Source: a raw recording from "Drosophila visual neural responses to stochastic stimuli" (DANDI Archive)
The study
The authors image motion-detection neurons in the optic lobe of living fruit flies viewing visual stimuli. They change ion channel expression in single cell types to ask how input timing sets speed tuning. T4 (light edges) and T5 (dark edges) are direction-selective; Mi1 is one excitatory input to T4.

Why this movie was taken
It is one of many recordings across genotypes; by its label (T4T5_GC6f_Mi1) this female fly is a genetic control, with the Mi1 driver but no manipulation. Two-photon imaging (930 nm) of GCaMP6f in T4 and T5, brighter as calcium rises. Left: fluorescence, fixed contrast. Right: dF/F against each pixel's 25th percentile in this clip, -57.9% (black) to +344.5% (white), dim pixels damped. The clip covers 0 to 59.69 s, the first 780 of 12762 raw frames, 4 averaged per frame (about 0.31 s each, taking the stated 13 Hz; the series header says 3 Hz, assumed wrong). Lightly smoothed, enlarged 2x; stored frames appear already motion-corrected, so black margins and jumps may occur. Stripes or uniform flicker are probably stray stimulus light. Scale and stimulus times are not stored; the view may be rotated or mirrored. Not chosen for its content; may be uneventful.

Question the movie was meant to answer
How does calcium in T4 and T5 behave during a visual-stimulus session in a control fly, for comparison with manipulated flies?

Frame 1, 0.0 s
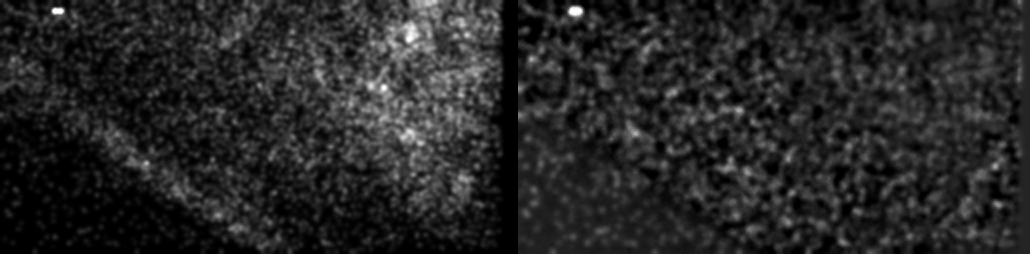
T4 and T5 are the neurons with which the fly's optic lobe first computes the direction of motion. From other work, T4 dendrites in the innermost medulla compare inputs across neighbouring columns, including excitation from Mi1, while T5 dendrites do the same in the lobula for dark edges. Both send axons to the lobula plate, whose four layers each receive terminals preferring one direction. Because the comparison depends on how quickly each input rises and falls, the study changes ion channels in single cell types; this fly carries the Mi1 driver without manipulation, so it shows the unaltered circuit.

GCaMP6f is dim at the start. T4/T5 processes form a narrow band bordering nearly signal-free tissue, and a broader, brighter zone of labelled neuropil lies across a weakly labelled region. The band is probably one layer of terminals or dendrites, but this view cannot settle which. Brightness here mixes expression, depth and resting calcium, so the brighter zone is not necessarily more active. The dF/F map shows only fine, scattered grain, the close-up included, with no layer or patch rising together, so the population appears near baseline. The saturated speck far from the bright zone is too isolated to read as a calcium response.

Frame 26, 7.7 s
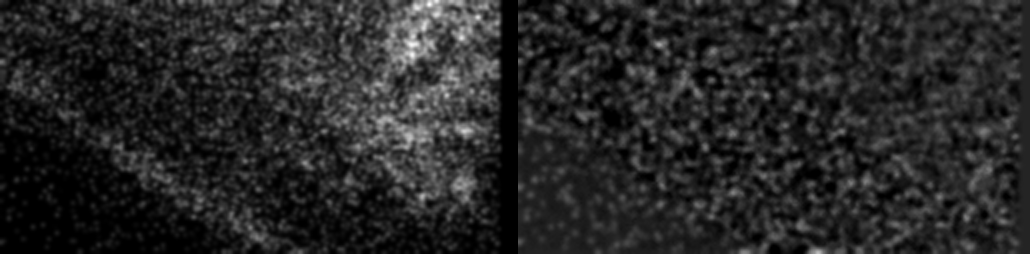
T4 and T5 stay near resting calcium through these first eight seconds. The narrow band and the broader labelled neuropil hold their places, and small changes in texture within the brighter zone have no matching dF/F rise. The scattered bright grains change position from one moment to the next instead of persisting or spreading along a process, as expected of photon noise in dim tissue.

In other recordings, T4 and T5 respond strongly to moving edges and only weakly to steady or uniform light, so this quiet would fit a blank or static screen. A motion stimulus that misses these cells' receptive fields or preferred directions could look the same, and without stimulus times the two cannot be separated. Weak responses in single terminals could also be hidden in the noise. The isolated saturated speck is gone by 1.2 s and does not return in the sampled moments, in keeping with its earlier reading as non-neural.

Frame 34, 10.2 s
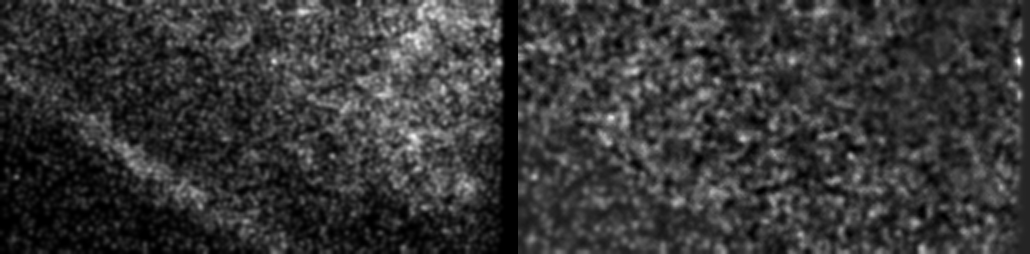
The narrow band of T4/T5 processes begins to brighten as light on the tissue starts to rise, while the broader neuropil stays near rest. From about 8.6 s an extra signal spreads evenly over the field, including the nearly unlabelled tissue, where it has more than doubled by 10.2 s. GCaMP6f cannot explain a rise where there are almost no labelled processes, so stray light from a brightening display is the likely source. Its slow climb would fit a bright area gradually entering the screen better than a sudden flash.

The band rises above this added light, by roughly 20% from 9.2 s and nearly 40% at 10.2 s, when a small dF/F patch sits on it. Single moments fluctuate, and tissue moving in depth could contribute, but the gain survives when the band's signal is summed across its whole width, so blur alone does not explain it. Calcium is probably entering many of its processes a little. T4 detects moving light edges and T5 dark ones (PMC5582866), so a rise with increasing light would suit T4.

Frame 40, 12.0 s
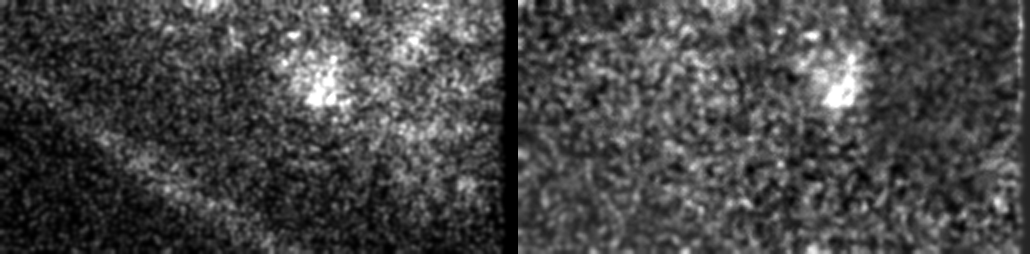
T4/T5 processes now respond strongly while the stray light keeps rising. The narrow band is raised by about 40 to 60% from 10.5 to 11.4 s, and weaker sites along the upper edge of the field join it from 10.8 s. By 11.7 s a small cluster beside the brighter neuropil brightens sharply; by 12.0 s the active area has enlarged and its core reaches the top of the dF/F scale, as the band begins to decline. Calcium has probably entered these processes as their inputs depolarised them.

T4 and T5 keep a map of visual space, so sites becoming active one after another would fit a light edge sweeping across the screen and crossing their receptive fields in turn. The light has climbed about halfway from its starting level towards what a fully lit screen might give, which makes a visual cause likelier than spontaneous activity, though no stimulus record confirms it. Stray light itself adds evenly to all tissue, so it cannot select one cluster, and the surrounding neuropil largely holds its pattern, which argues against tissue movement.

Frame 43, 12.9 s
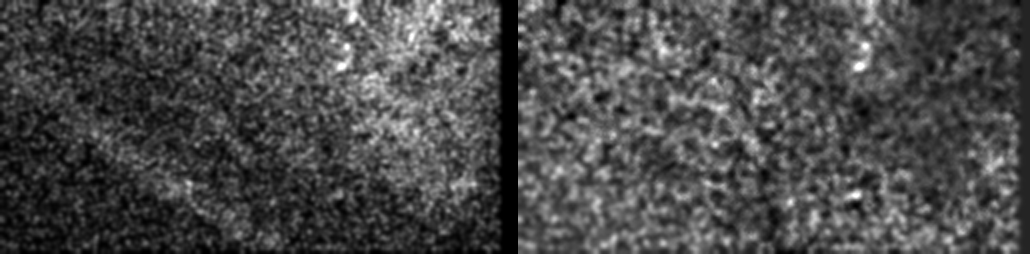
The T4/T5 calcium response subsides within about a second, and its strongest part moves steadily away from the narrow band as it does so. At 12.3 s the active area has a branched shape, its peak nearer the brighter neuropil; the original core is fading. By 12.6 s only the farther part stays near the top of the dF/F scale, and by 12.9 s two small spots remain farther out still. Weaker sites along the upper edge fade over the same second, and the band, raised while the light first climbed, is back near its resting level. Calcium is probably being pumped out as input ends; GCaMP6f's own decay limits how fast this can appear.

Early fading of the core beside a later, farther peak fits a feature crossing neighbouring receptive fields better than a patch that simply spreads and shrinks. Stray light is still rising, in keeping with an edge still travelling over the screen. Thin dF/F lines along the band's edge at 12.3 and 12.6 s probably come from slight tissue movement, but neither the band nor the neuropil shifts as far as the active site.

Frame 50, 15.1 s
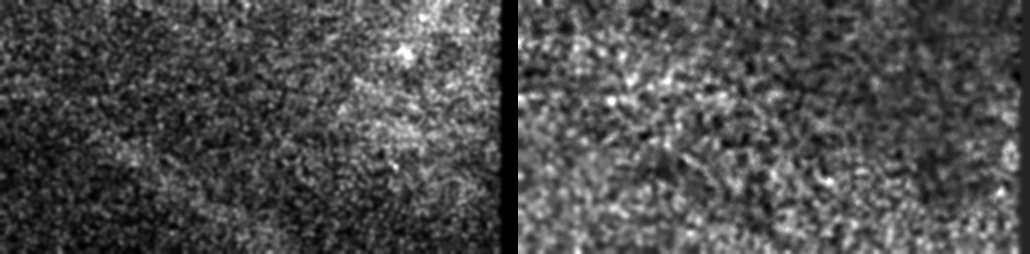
The T4/T5 response is over although the stray light stays high: the two small spots left at 12.9 s have faded by 13.2 s, and those processes remain near baseline through 15.1 s. The cluster was active for roughly 1.5 s. Such a prompt return suggests that calcium entry stopped and pumps cleared the remainder, although GCaMP6f's decay blurs the exact end of input.

The extra light levels off by about 14.8 s at roughly six times its starting value in unlabelled tissue, so the screen has probably become bright and stopped changing. The cells were active while the light rose and fell silent before and as it levelled, which is how motion detectors should behave: in other work, control T4 and T5 hardly respond to full-field flashes (PMC13211874). The event therefore fits the passage of a bright edge better than a response to brightness itself. Bright spots in the broader neuropil, one standing out at 15.1 s, lack a matching dF/F rise and probably mark densely labelled processes. The narrow band looks more diffuse against the added light, without activity above it.

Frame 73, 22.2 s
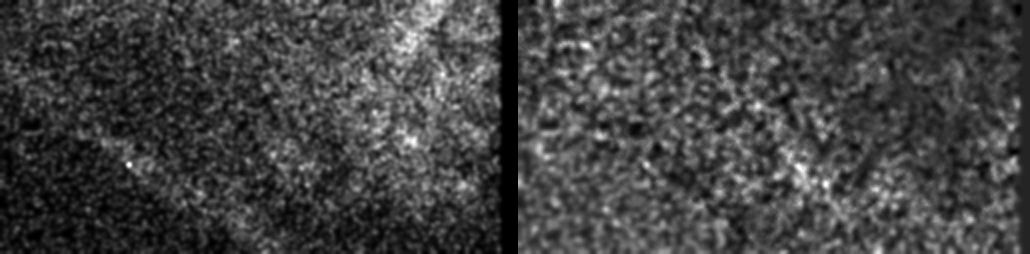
T4 and T5 remain near resting calcium for almost all of the next seven seconds, while the stray light first holds steady and then begins to fall. Through about 20 s the unlabelled tissue stays at its raised level, as under a steadily bright screen, and no layer or group of processes rises and stays raised. This quiet under constant light supports the view that change or motion, not brightness, drove the earlier event.

From about 20 s the light declines, and by 22.2 s roughly a third of the extra signal has gone, so a dark area may be spreading over the screen. At 22.2 s a small dF/F patch appears between the narrow band and the broader neuropil, with a faint matching rise in GCaMP6f. A few processes may be starting to respond, but the patch is only modestly above the flicker. Texture elsewhere is smeared sideways in the same moment, so tissue movement could also produce it; persistence or onward passage would favour calcium. The band itself shows no sustained rise.

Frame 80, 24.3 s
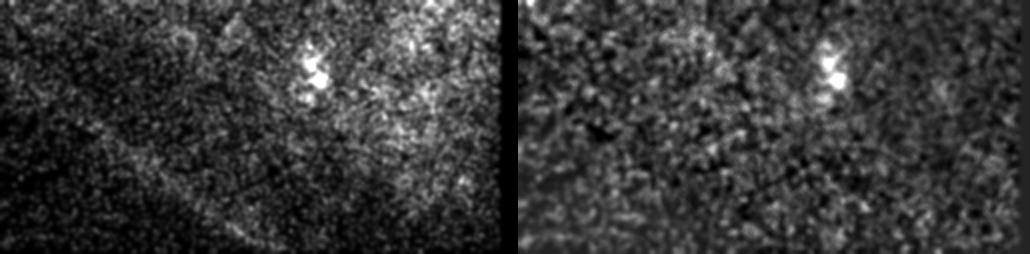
T4/T5 processes beside the brighter neuropil enter a second clear calcium response, this time while the stray light is falling. A compact spot rises in GCaMP6f and dF/F from 23.1 s, peaks at 23.4 s and weakens by 23.7 s. Signal then appears farther from the narrow band at 24.0 s, and by 24.3 s two or three adjoining puncta there are strongly raised. These could be neighbouring terminals or swellings along one neurite. The weak patch at 22.2 s was still faintly raised at 22.5 s and lay nearer the band, so it may have been the start of the same passage, though it is close to the noise.

The order fits a feature crossing the retinotopic map, again away from the band. By 24.3 s more than half of the extra light is gone, as if a dark edge were sweeping over the bright screen. T5 responds to moving dark edges and T4 to light ones (PMC5582866), so these are probably T5 processes. In keeping with that, the narrow band, which rose with increasing light, now stays at rest. Tissue shifts far less than the active site, so movement alone is unlikely.

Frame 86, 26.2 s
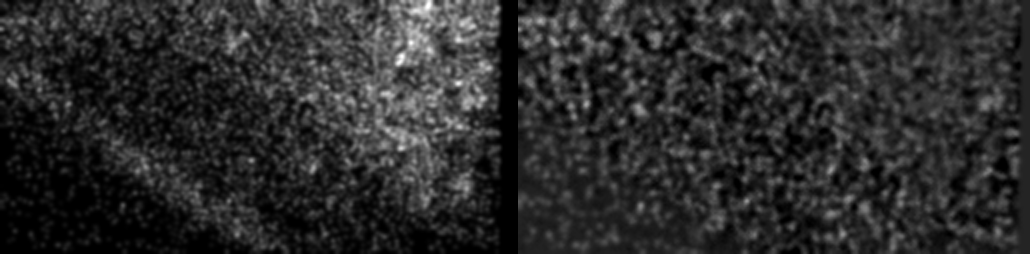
The second T4/T5 response travels on and ends: activity passes from the puncta raised at 24.3 s to processes progressively farther from the narrow band. By 24.6 s the lower puncta weaken as new ones rise beyond them, by 24.9 s the peak lies in the newer group, and by 25.2 s only a short streak remains at the edge of the imaged field. It is gone at 25.5 s, about 2 s after the clear onset, but activity may have continued out of view, so calcium clearance is not the only possible ending.

This supports successive recruitment of neighbouring processes, each returning quickly toward rest. The stray light falls back to its starting level over the same seconds, so a dark edge completing its sweep is the likeliest drive. Small, weak patches within the broader neuropil also rise at 24.3 to 24.9 s, perhaps other terminals reached by the same edge. The narrow band stays at rest and shifts much less than the activity, arguing against whole-tissue drift. The one-frame saturated speck at 25.8 s is probably non-neural.

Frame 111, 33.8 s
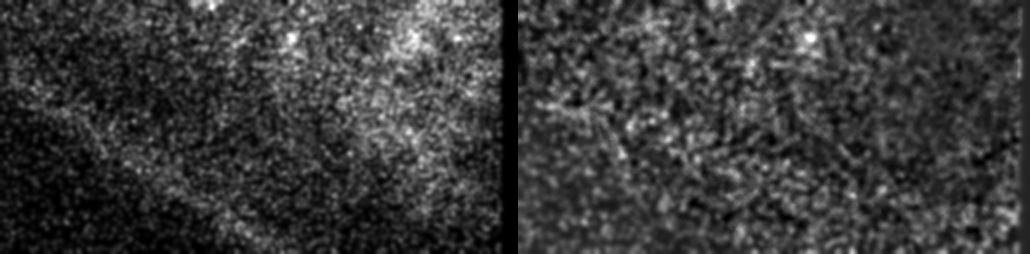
T4 and T5 stay near resting calcium for most of this interval, then begin to respond again as the light returns. From 26.2 to 32.6 s, with stray light at its lowest level, no group of processes stays raised. From about 32.6 s the unlabelled tissue brightens again, as it did before the first event, so the screen is probably brightening a second time. At 33.8 s a compact spot in the weakly labelled region beside the brighter neuropil rises in both GCaMP6f and dF/F, with weaker sites at the upper edge of the field. Calcium may be entering a few processes, but one moment cannot exclude a bright structure shifting into the plane; persistence or onward spread would favour calcium.

The added light cannot explain a spot well above its surroundings. A thin dF/F line along the band's outer edge, where the band also looks displaced, suggests slight tissue movement, though the band as a whole is also a little brighter and could be starting to respond. Silence in steady darkness and activity on its ending would fit cells driven by change.

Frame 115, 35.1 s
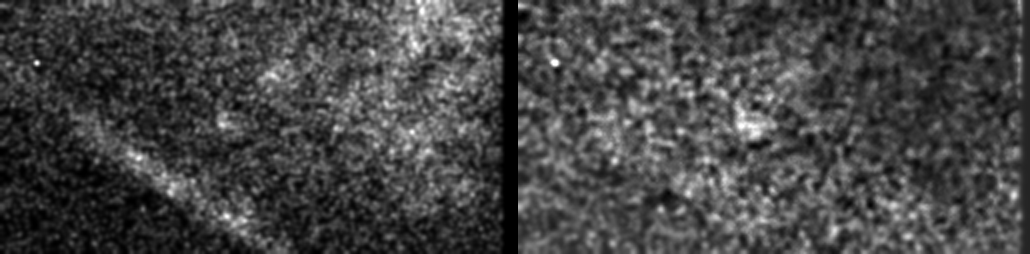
T4/T5 processes in the weakly labelled region confirm the third local response, and the narrow band responds with them. The spot at 33.8 s gives way by 34.2 s to a larger, strongly raised cluster slightly nearer the band. The cluster peaks around 34.2 to 34.5 s, weakens by 34.8 s and is nearly gone at 35.1 s. It looks partly ring-like around a darker centre, which could be adjoining terminals or a curved neurite. At 35.1 s a weaker patch appears still nearer the band, so activity is passing toward the band, opposite to the first two events, as an edge moving the other way across the map could produce.

Meanwhile the band brightens along much of its visible length, by about half at 34.8 s and 70% at 35.1 s above the added light, more than sharpening alone would give. It also rose during the first brightening and not while the light fell, so it probably holds T4 processes driven by light edges; T4 dendrites form such a thin layer in the innermost medulla (PMC5435463). Each clear event has come while the light was changing, which points to the stimulus more than to spontaneous activity.

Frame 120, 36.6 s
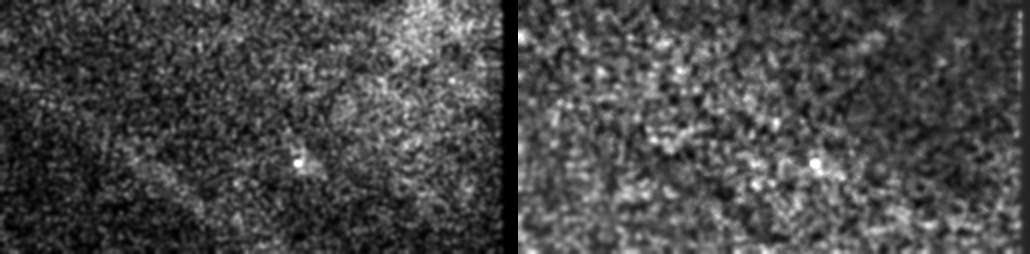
The third T4/T5 response continues toward the narrow band as a weaker passage. The patch at 35.1 s is still slightly raised in GCaMP6f at 35.4 s and gone by 35.7 s. From 36.0 s another faint spot rises, also much nearer the band than the strong cluster was but farther along it, and by 36.6 s it has a saturated core with a softer fringe, matched by dF/F. Persistence with growth fits calcium entering one or a few processes better than photon noise. The order, from strong cluster to two nearer sites, is what an edge still crossing the map could produce, although the gap of about half a second means the last site could also be a separate response.

The narrow band returns from its peak over the same period, still about 45% above rest at 35.4 s and level again by 36.6 s, so its calcium rise outlasted the cluster. Stray light is approaching its upper level, as if the bright edge had nearly filled the screen. The band shifts slightly, and movement in depth may add to these changes.

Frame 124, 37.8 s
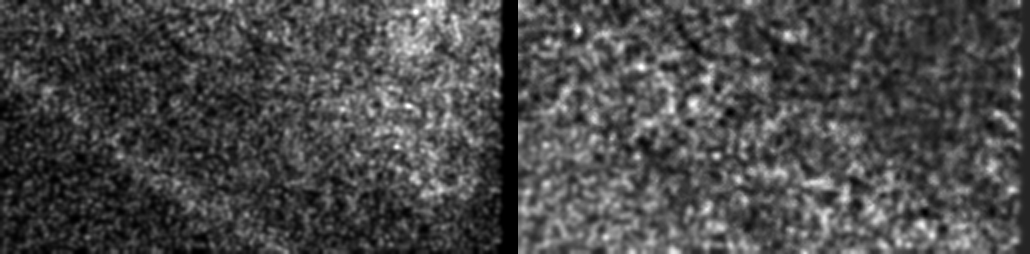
The small T4/T5 site near the narrow band finishes a modest but clear response and returns toward rest. It peaks around 36.6 s, stays raised in the same place at 36.9 and 37.2 s with a patchy dF/F rise around it, leaves only a trace at 37.5 s and is gone at 37.8 s. The saturated core at 36.6 s may include a chance speck, but the surrounding patch also rose and fell over about 1.5 s, which fits calcium entering and being cleared from a few processes. A lower peak than in the main cluster could mean weaker drive, poorly matched direction or processes partly out of the plane.

The site does not itself travel; it is probably the latest stop in the passage toward the band that began at 33.8 s. Stray light reaches its upper level by about 37.8 s, so the edge that probably drove the passage has left or stopped. The narrow band shifts and broadens slightly, with a thin dF/F line along it at 37.5 s, but its total signal is at rest, so movement explains that line better than calcium.

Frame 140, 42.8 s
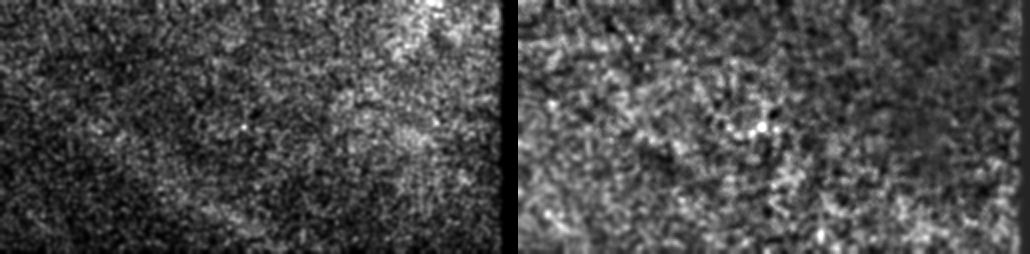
T4 and T5 stay near resting calcium for about five more seconds, and a small group of processes may just be starting to respond at the end. From 37.8 to 41.8 s no spot persists across the sampled moments. The site that rose weakly at 36 to 37 s does not recover, so nothing suggests sustained drive there.

At 42.8 s a GCaMP6f speck appears in the weakly labelled tissue between the narrow band and the broader neuropil, and in dF/F it sits at one end of a short arc of raised puncta. An arc is less expected of photon noise than a lone grain, and could be a neurite with swellings as calcium enters. But the speck alone resembles the chance core at 36.6 s, and the band is more diffuse in the same moment, so movement is possible too. Persistence or spread would favour calcium. The rest of the labelled population, including the band, shows no coherent rise.

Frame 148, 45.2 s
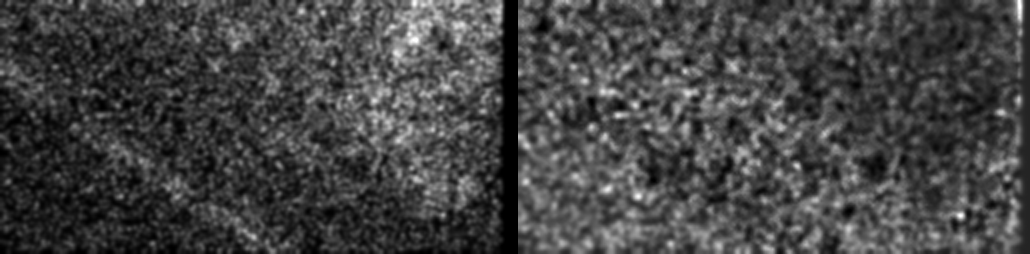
T4 and T5 remain near resting calcium, and the possible response at 42.8 s is not borne out. The arc of puncta is gone by 43.1 s, whereas the clear responses earlier took about a second or more to run their course, so the arc was probably a chance alignment of photon noise. Another lone speck at 43.1 s and a small dF/F patch near the upper edge of the field at 43.7 s each fail to persist, so neither shows calcium entering a process.

The narrow band blurs and sharpens repeatedly, and is crisp again at 45.2 s without a matching dF/F rise, so slight tissue movement in depth is likelier than activity in that layer here.

The stray light has stayed near its upper level since about 37.8 s and only starts to slip near the end, so the screen has probably been steadily bright. Every clear event so far came while the light was rising or falling. Quiet on this plateau, as at 15 to 20 s, is therefore expected of motion detectors and does not count against a repeating stimulus.

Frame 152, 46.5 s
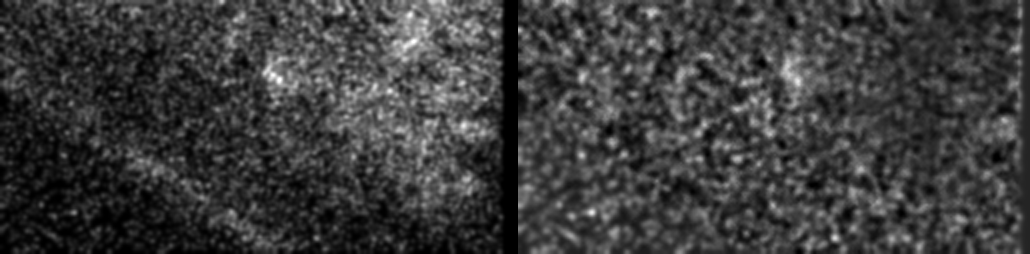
A few T4/T5 processes in the weakly labelled tissue beside the brighter neuropil may be starting another local response, just after the stray light begins to fall steeply. The extra light drops by about a third between 45.5 and 45.8 s, as if a dark area had begun to cover the screen. Little stands out among the processes through 46.2 s; at 46.5 s a compact group of adjoining puncta brightens in GCaMP6f, and a modest dF/F patch rises at the same place. Several puncta together fit calcium entering neighbouring terminals or one neurite better than a lone photon-noise grain does, unlike the single specks at 45.5, 45.8 and 46.2 s, none of which lasts into the next moment.

The rise is weaker than the peaks of the three clear events and has been seen only once; persistence or spread would favour calcium. A response during dimming would again suit T5, which detects dark edges. The narrow band stays near rest, as it did when the light fell before, although it broadens and shifts slightly.

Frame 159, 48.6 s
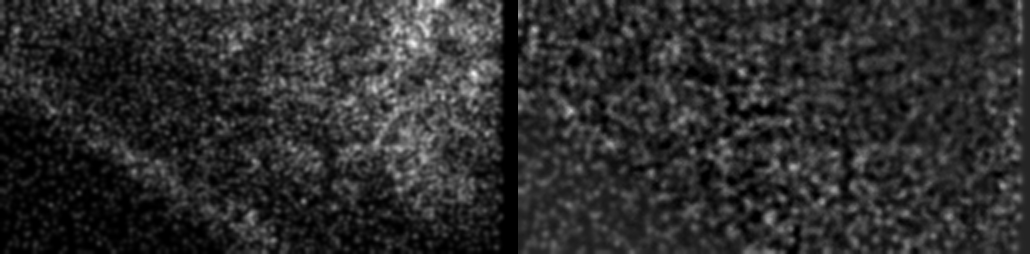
T4/T5 processes beside the brighter neuropil complete a fourth local response, confirming the tentative onset at 46.5 s. By 46.8 s the puncta merge into a larger, brighter cluster with a clear matching dF/F rise. At 47.1 s GCaMP6f is still raised there, but the dF/F peak is weaker and more spread out. By 47.4 s a diffuse patch remains, displaced toward the narrow band, and faint signal lies nearer the band still at 47.7 to 48.3 s. Calcium probably entered quickly as input arrived and was cleared from the main cluster within about 1.5 s.

The passage toward the band repeats the direction of the third event and reverses that of the first two. The faint later patches follow on in place and time, so they are probably its weak continuation, although each is close to the noise. Stray light is falling throughout, so a dark edge moving over the screen in the same direction as the preceding bright one would explain both the timing and the path, with T5 the likely responder. The narrow band shows no rise, and it shifts little while the cluster peaks, so tissue movement is a less likely cause.

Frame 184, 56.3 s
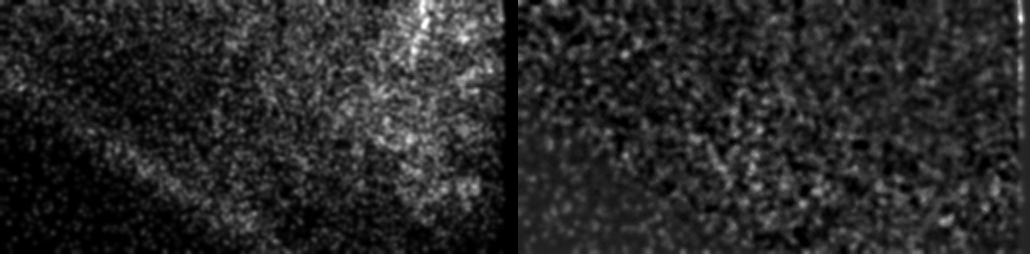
T4/T5 processes close to the narrow band give a weak last response as the light finishes falling, then the labelled population rests. From 48.9 to about 49.8 s a small, elongated patch between the band and the broader neuropil is raised in both GCaMP6f and dF/F, and it is gone by 50.2 s. It lasts about a second in one place while the neuropil around it does not move, so calcium in a few processes is likelier than noise or movement. It lies where the third event also ended at 36 to 37 s, and it extends the fourth event's passage toward the band, so the same processes were probably reached late by both edges, the brightening one and the dimming one.

The stray light returns to its lowest level by about 51 s and stays there, as under a dark, unchanging screen, and no other response follows; the dF/F speck at 51.1 s does not recur. At 56.3 s a bright, thin streak stands out within the broader neuropil without a comparable dF/F rise, so it is probably a densely labelled neurite brought into view by slight tissue movement.

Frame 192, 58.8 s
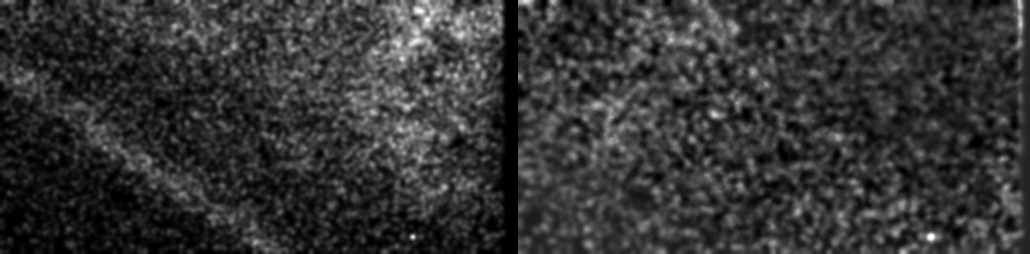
T4/T5 processes may be starting to respond as the light begins a third rise. From about 57 s the nearly unlabelled tissue brightens again, as it did from about 8.6 and 32.6 s, so the likely screen change recurs every 24 s. The narrow band rises with it, by roughly 20 to 25% at 58.5 and 58.8 s after subtraction of the added light. It brightened during both earlier rises and stayed at rest during both falls, so this is more probably calcium than focus, and supports a band dominated by T4 processes.

In the weakly labelled tissue near the upper edge of the field, a faint, diffuse rise appears in GCaMP6f and dF/F in the same two moments. A few processes may be taking in a little calcium there, as sites along that edge did early in the first event, but the rise is weak and the band shifts slightly. The streak in the broader neuropil at 56.3 s soon fades without a dF/F rise, as expected if densely labelled neurites shift through the plane. Lone specks at 56.6, 57.2 and 58.8 s are probably noise.

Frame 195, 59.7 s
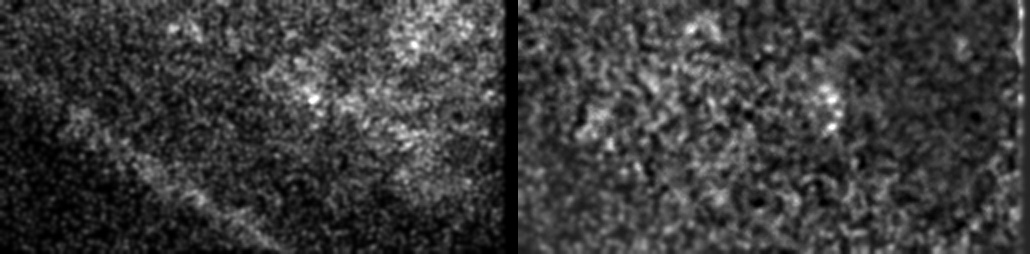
T4/T5 processes begin a fifth response as the clip ends, during the third rise in stray light. Near the upper edge of the field a compact pair of puncta brightens at 59.4 s in both GCaMP6f and dF/F and stays in place at 59.7 s. By then a stronger group of puncta has risen beside the broader neuropil, its dF/F forming a short arc. The narrow band is also raised, by about 20 to 40% at 59.1 to 59.7 s, as in both earlier brightenings. Calcium is probably entering processes at each site as a light edge reaches their receptive fields.

The group beside the neuropil lies where the first event's core appeared at 11.7 s, 48.0 s earlier and at the same stage of the light rise. The same processes answering at the same stage suggests that one stimulus sequence has come round again. This group is seen only once and its later path is cut off, so the repeat is not complete. Still, place, timing and the band agree, which favours a repeating visual drive over spontaneous activity. Most of the broader neuropil shows no response, so in this plane strong activity remains local and brief.

